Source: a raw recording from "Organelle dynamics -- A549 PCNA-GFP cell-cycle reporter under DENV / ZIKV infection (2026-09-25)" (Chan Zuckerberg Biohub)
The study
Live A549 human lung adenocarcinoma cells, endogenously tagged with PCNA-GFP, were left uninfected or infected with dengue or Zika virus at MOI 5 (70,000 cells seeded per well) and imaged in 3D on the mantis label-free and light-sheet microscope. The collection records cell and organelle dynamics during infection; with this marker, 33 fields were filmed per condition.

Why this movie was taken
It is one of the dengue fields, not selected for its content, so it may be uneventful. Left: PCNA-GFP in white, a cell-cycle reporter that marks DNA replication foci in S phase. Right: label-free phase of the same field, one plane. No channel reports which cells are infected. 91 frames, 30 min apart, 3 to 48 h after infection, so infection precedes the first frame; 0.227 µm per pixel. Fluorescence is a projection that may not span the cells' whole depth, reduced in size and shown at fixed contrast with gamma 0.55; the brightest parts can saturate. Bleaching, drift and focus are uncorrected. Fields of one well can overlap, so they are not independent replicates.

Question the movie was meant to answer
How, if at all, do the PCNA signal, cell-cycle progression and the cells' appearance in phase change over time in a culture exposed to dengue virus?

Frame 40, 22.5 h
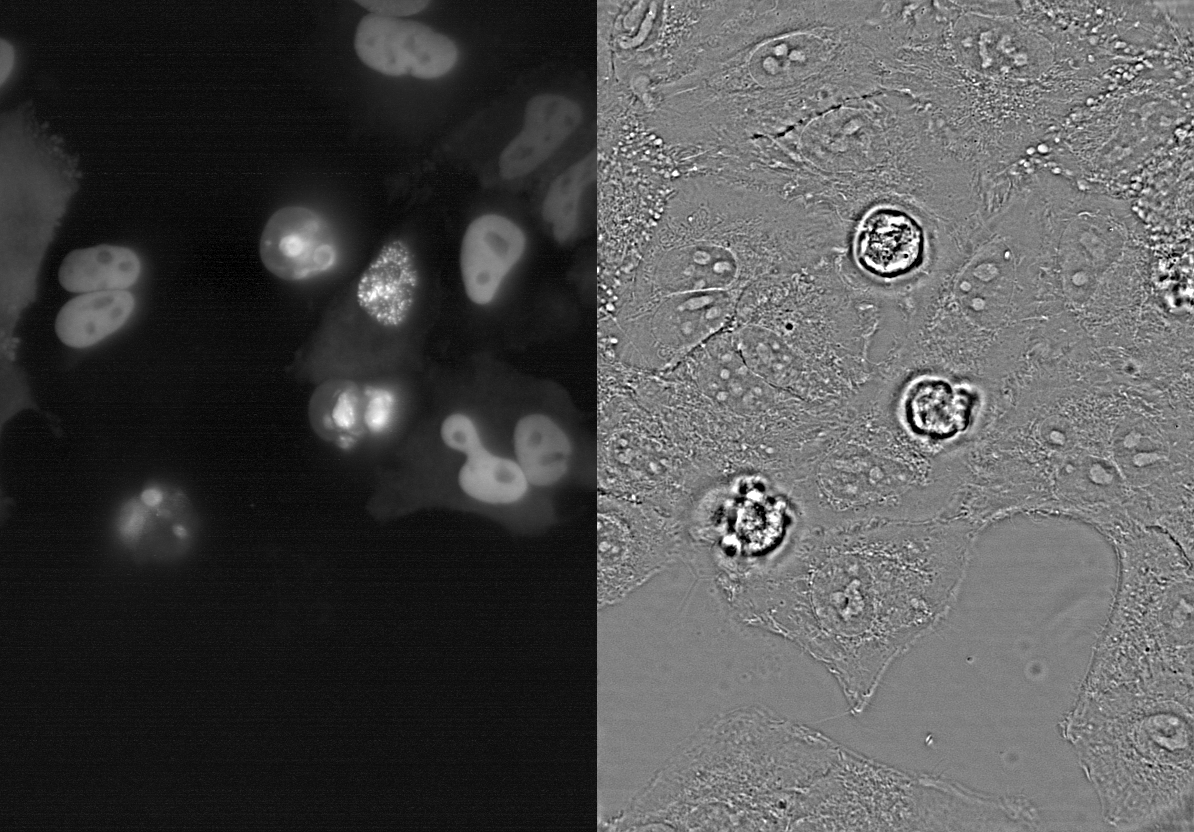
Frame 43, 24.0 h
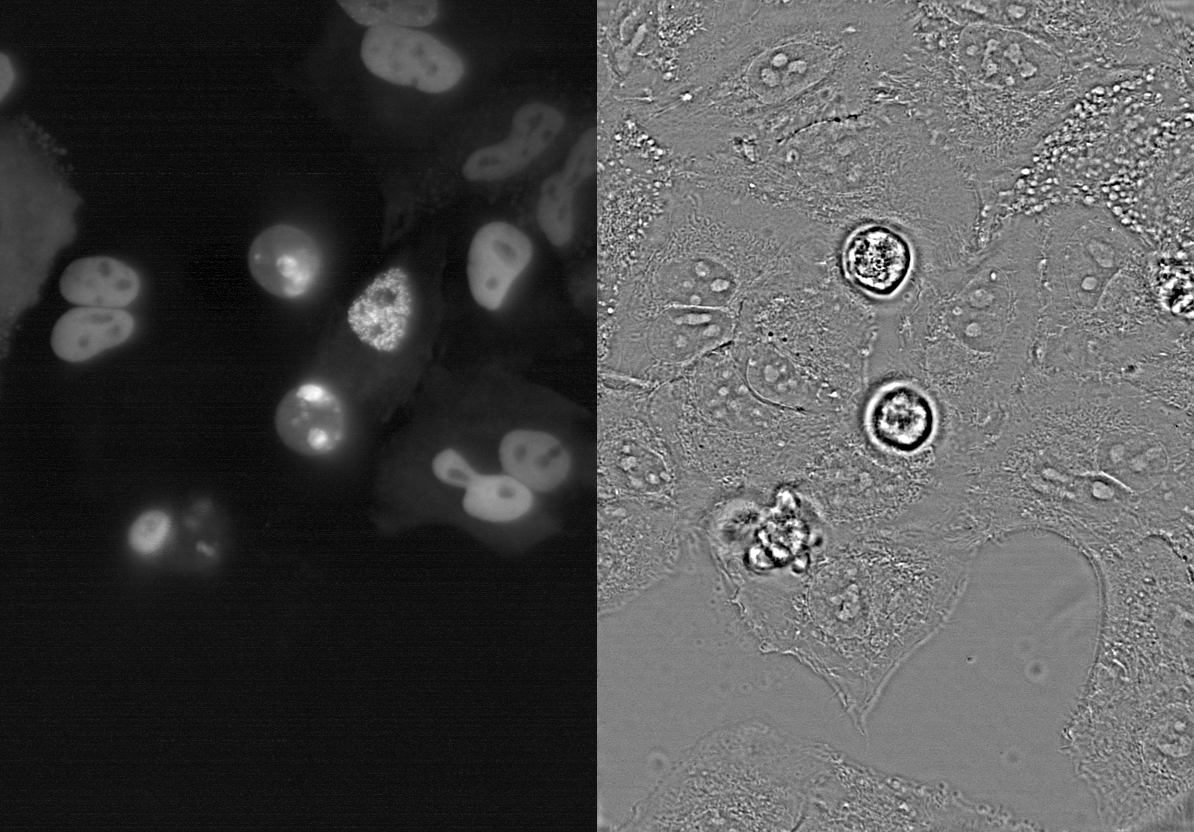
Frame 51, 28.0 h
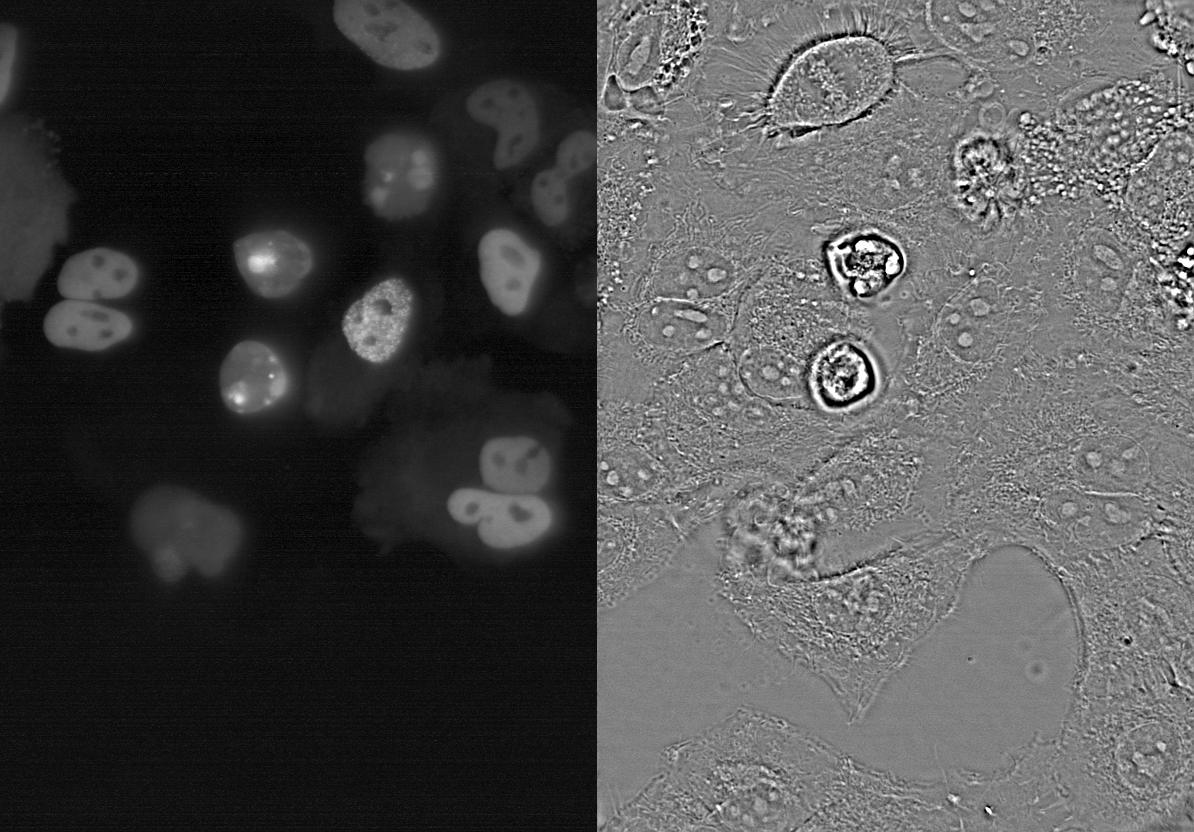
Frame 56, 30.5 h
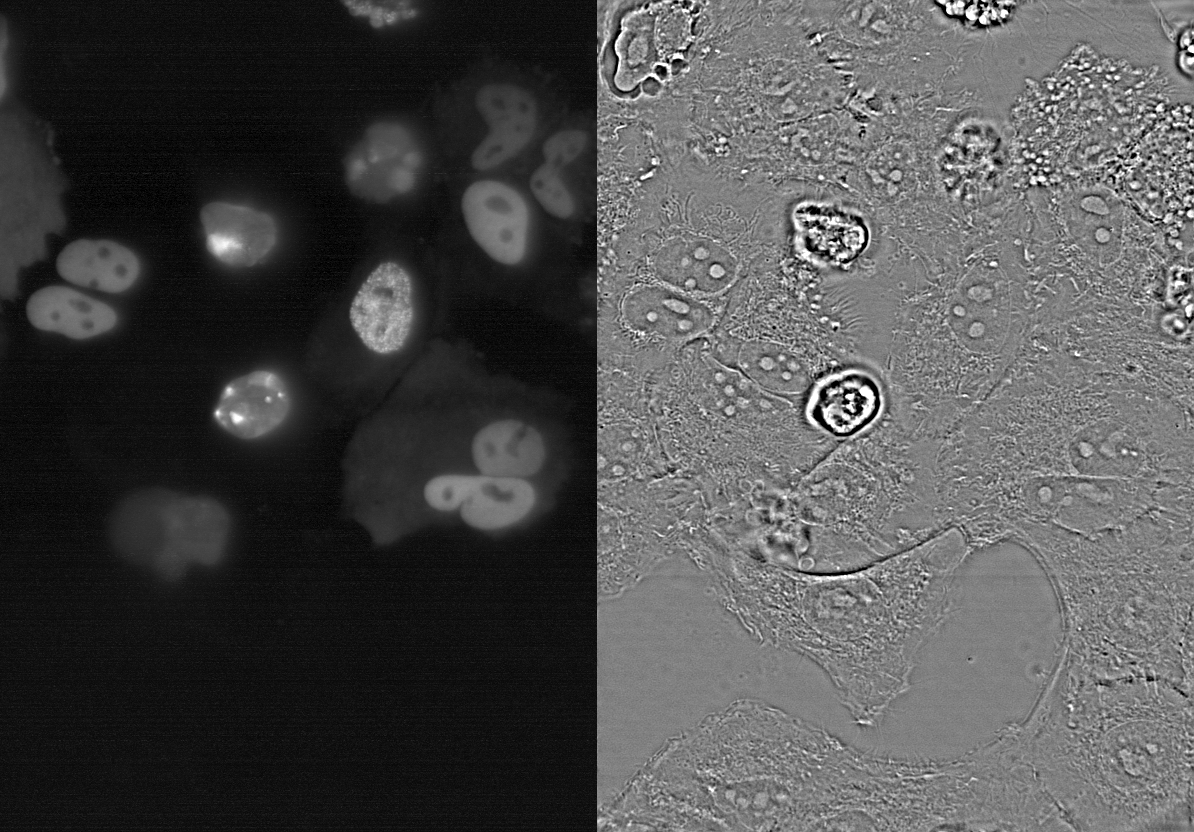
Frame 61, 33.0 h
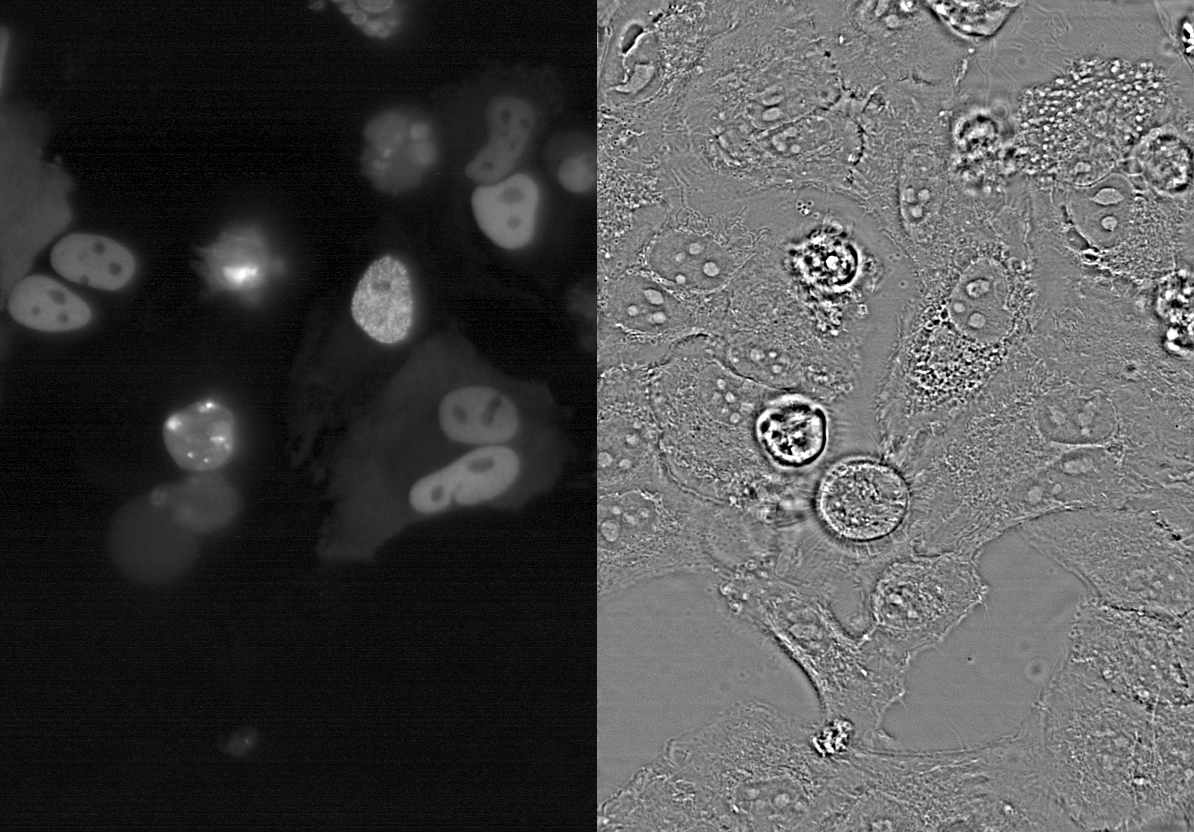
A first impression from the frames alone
One cell keeps an early-S-like PCNA pattern for about 14 h, fades without late-S clumps and never divides, yet outlives most marked neighbours. Frames: foci load abruptly at 22.5 h and become a dense fine speckle that stays much the same to about 34-36 h. The speckle then thins to a faint grain that is gone near 45 h. The few large late-S clumps seen in the lobed nuclei at 9.0 h and the right-edge nucleus at 14.5 h never appear. The nucleus stays bright with clear nucleoli to 48 h and does not enter mitosis. Established knowledge: fork slowing or checkpoint activation can hold cells in early-like replication patterns. Inference: origins fired, but the programme stalled or ran slowly and ended in a G2-like or incompletely replicated state, compatible with survival. Alternatives are residual clamps not tied to active forks, repair loading, or late clumps missed outside the projection.

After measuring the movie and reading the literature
Dengue-dish cell's DNA-copying spots fade without maturing
In a dengue-exposed dish, one cell switched on its DNA-copying spots normally, but they faded slowly over about 14 hours without forming the large late-stage clumps seen in uninfected cells, and the cell neither divided nor died before filming ended.

The deciding tests, EdU, DNA content, checkpoint markers and viral antigen, cannot be run on this movie, and no channel shows which cells are infected. What follows is about the pattern of PCNA, not its cause.

The cell is one of two daughters of a nucleus that rounded at 11 h. After roughly 11 h it loaded PCNA between two frames, at 22.5 h, as strongly as uninfected cells do, and for about 7 h its texture stayed in their range. Then it diverged. In uninfected A549 cells the foci soften, coarsen into bright clumps and vanish abruptly. All 12 usable control S phases rise late. The target instead thins, lying below all 12 by 10-11 h after onset; it is smooth by about 44-45 h and shows no mitosis in at least 11 h. Mean intensity, edges and saturation argue against bleaching or defocus, and phase shows an intact nucleus. A partial-depth projection could hide clumps near the top or bottom, although it shows them in five of five nuclei of this movie already replicating at the start.

The first reading needs two corrections. The foci did not last unusually long: 14.5 h is within the control 12-18.5 h. And faint rim dots suggest that the pattern may have advanced a little rather than frozen.

One neighbour, #13, entered S at 8 h, faded likewise, and died at 25 h. Another, #7, counts against a general rule: its texture rose into the control range before its foci dispersed, reloaded, and the cell died. A fourth died too soon. So the fade is 2 of 3 evaluable late entrants against 0 of 12 controls, and 1 of 2 without the cell chosen for it. No other infected movie opened gave a clear repeat; a Zika entrant died after about 7 h, and dengue 0211 offered no test. In 0211 only two of four nuclei replicating at the start divided, so early cells are not reliably spared. Growth and PCNA accumulation do not help: #13 resembles controls in both, and the target's area is noisy.

The best account, at about even odds, is an S phase that did not progress normally. Low-dose hydroxyurea gives a similar look in HeLa (PMC3447815), but those cells finish and divide. Dengue's repression of host translation (PMC5225315) is a possible cause, not a shown one. A dim but complete S phase followed by G2 arrest, or stress from a dying culture, remains open. It is a lead for scoring late-S clumps across the archive's 33 fields per condition.

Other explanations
The probabilities overlap.
1. Complete but dim or flat S phase, then G2 arrest: ~0.25. For: smooth bright final nucleus, late area +27%, PCNA x1.78, rim dots. Against: no late pattern. Needs DNA content.
2. Late clumps lost by the projection or sampling: ~0.15. For: the projection may omit depth; 30-min frames. Against: it shows clumps in 5/5 early nuclei here and in the completed controls, over hours.
3. Stress from the culture or dying neighbours, not virus in this cell: ~0.25. For: death all around, no infection marker, one well per condition. Against: control wells keep cycling; does not exclude a well effect.
4. Repair loading or residual clamps: ~0.1. For: slow decay. Against: onset ~11 h after division resembles control S entry. Cannot be excluded without EdU.
5. Natural variation between cells: ~0.1. For: n = 2 of 3, one chosen. Against: 0 of 12 controls.
6. Bleaching, focus, saturation, tracking: ~0.03. Against: rising mean, retained edges, continuous track.

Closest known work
Nearest opened: PMC3447815 (passages). Same: live endogenous PCNA, early-S-like fine foci for ~15 h without a late peak. Differs: hydroxyurea in synchronised HeLa, S lengthened to 16-20 h, cells complete S and divide; no virus. Left as new: a similar look in 2 cells of a dengue-exposed A549 field, with normal focus duration and no division seen.
PMC5225315 (opened, passages): dengue represses host translation, also in A549. Same virus and cell type; no S-phase result in the passages returned.
Abstracts only: PMC10653888 (stress response and translation in dengue/Zika); PMC9093132 (Zika, DNA damage and unscheduled mitosis in neural progenitors, a different outcome); PMC9235186 and PMC9937006, S-phase arrest with other RNA viruses; PMC9640912 (live dengue ER reporter, no cell cycle).
Recalled, not found, untested leads: Zika S-phase arrest in neural progenitors; histone supply limiting fork speed.

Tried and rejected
- 'Unusually long focus phase': rejected, 14.5 h lies within 12-18.5 h.
- 'Late entrants never progress': rejected as a rule by main #7.
- 'Cells in S at 3 h finish and divide': rejected as a rule by 0211, 2 of 4 divided.
- Small nuclear growth as evidence of unfinished replication: dropped as unreliable.
- Bleaching, saturation, defocus, track swap: rejected for the target.
- Other8 #1 swaps nuclei and other7 #10 drops within 5 frames: not used. #13's automatic late/dip of 1.94 is its death at fr 45. Other8 #2's p99 maximum (2.62) falls after mitosis in the plot and is no longer cited.
- Main #24, #27, #28 and late 0211 rises are dying nuclei.
- A check returned nothing; redone in a check.
- Folders other3 and other4 were on disk though I had not opened them; my script swept them in. Identity unverified and beyond the five-movie limit, so excluded from all counts. For openness: there one nucleus faded early without a late rise, others kept foci for many hours.
- Two last literature searches did not run; none of the checks now requested could be run, as no calls remain.

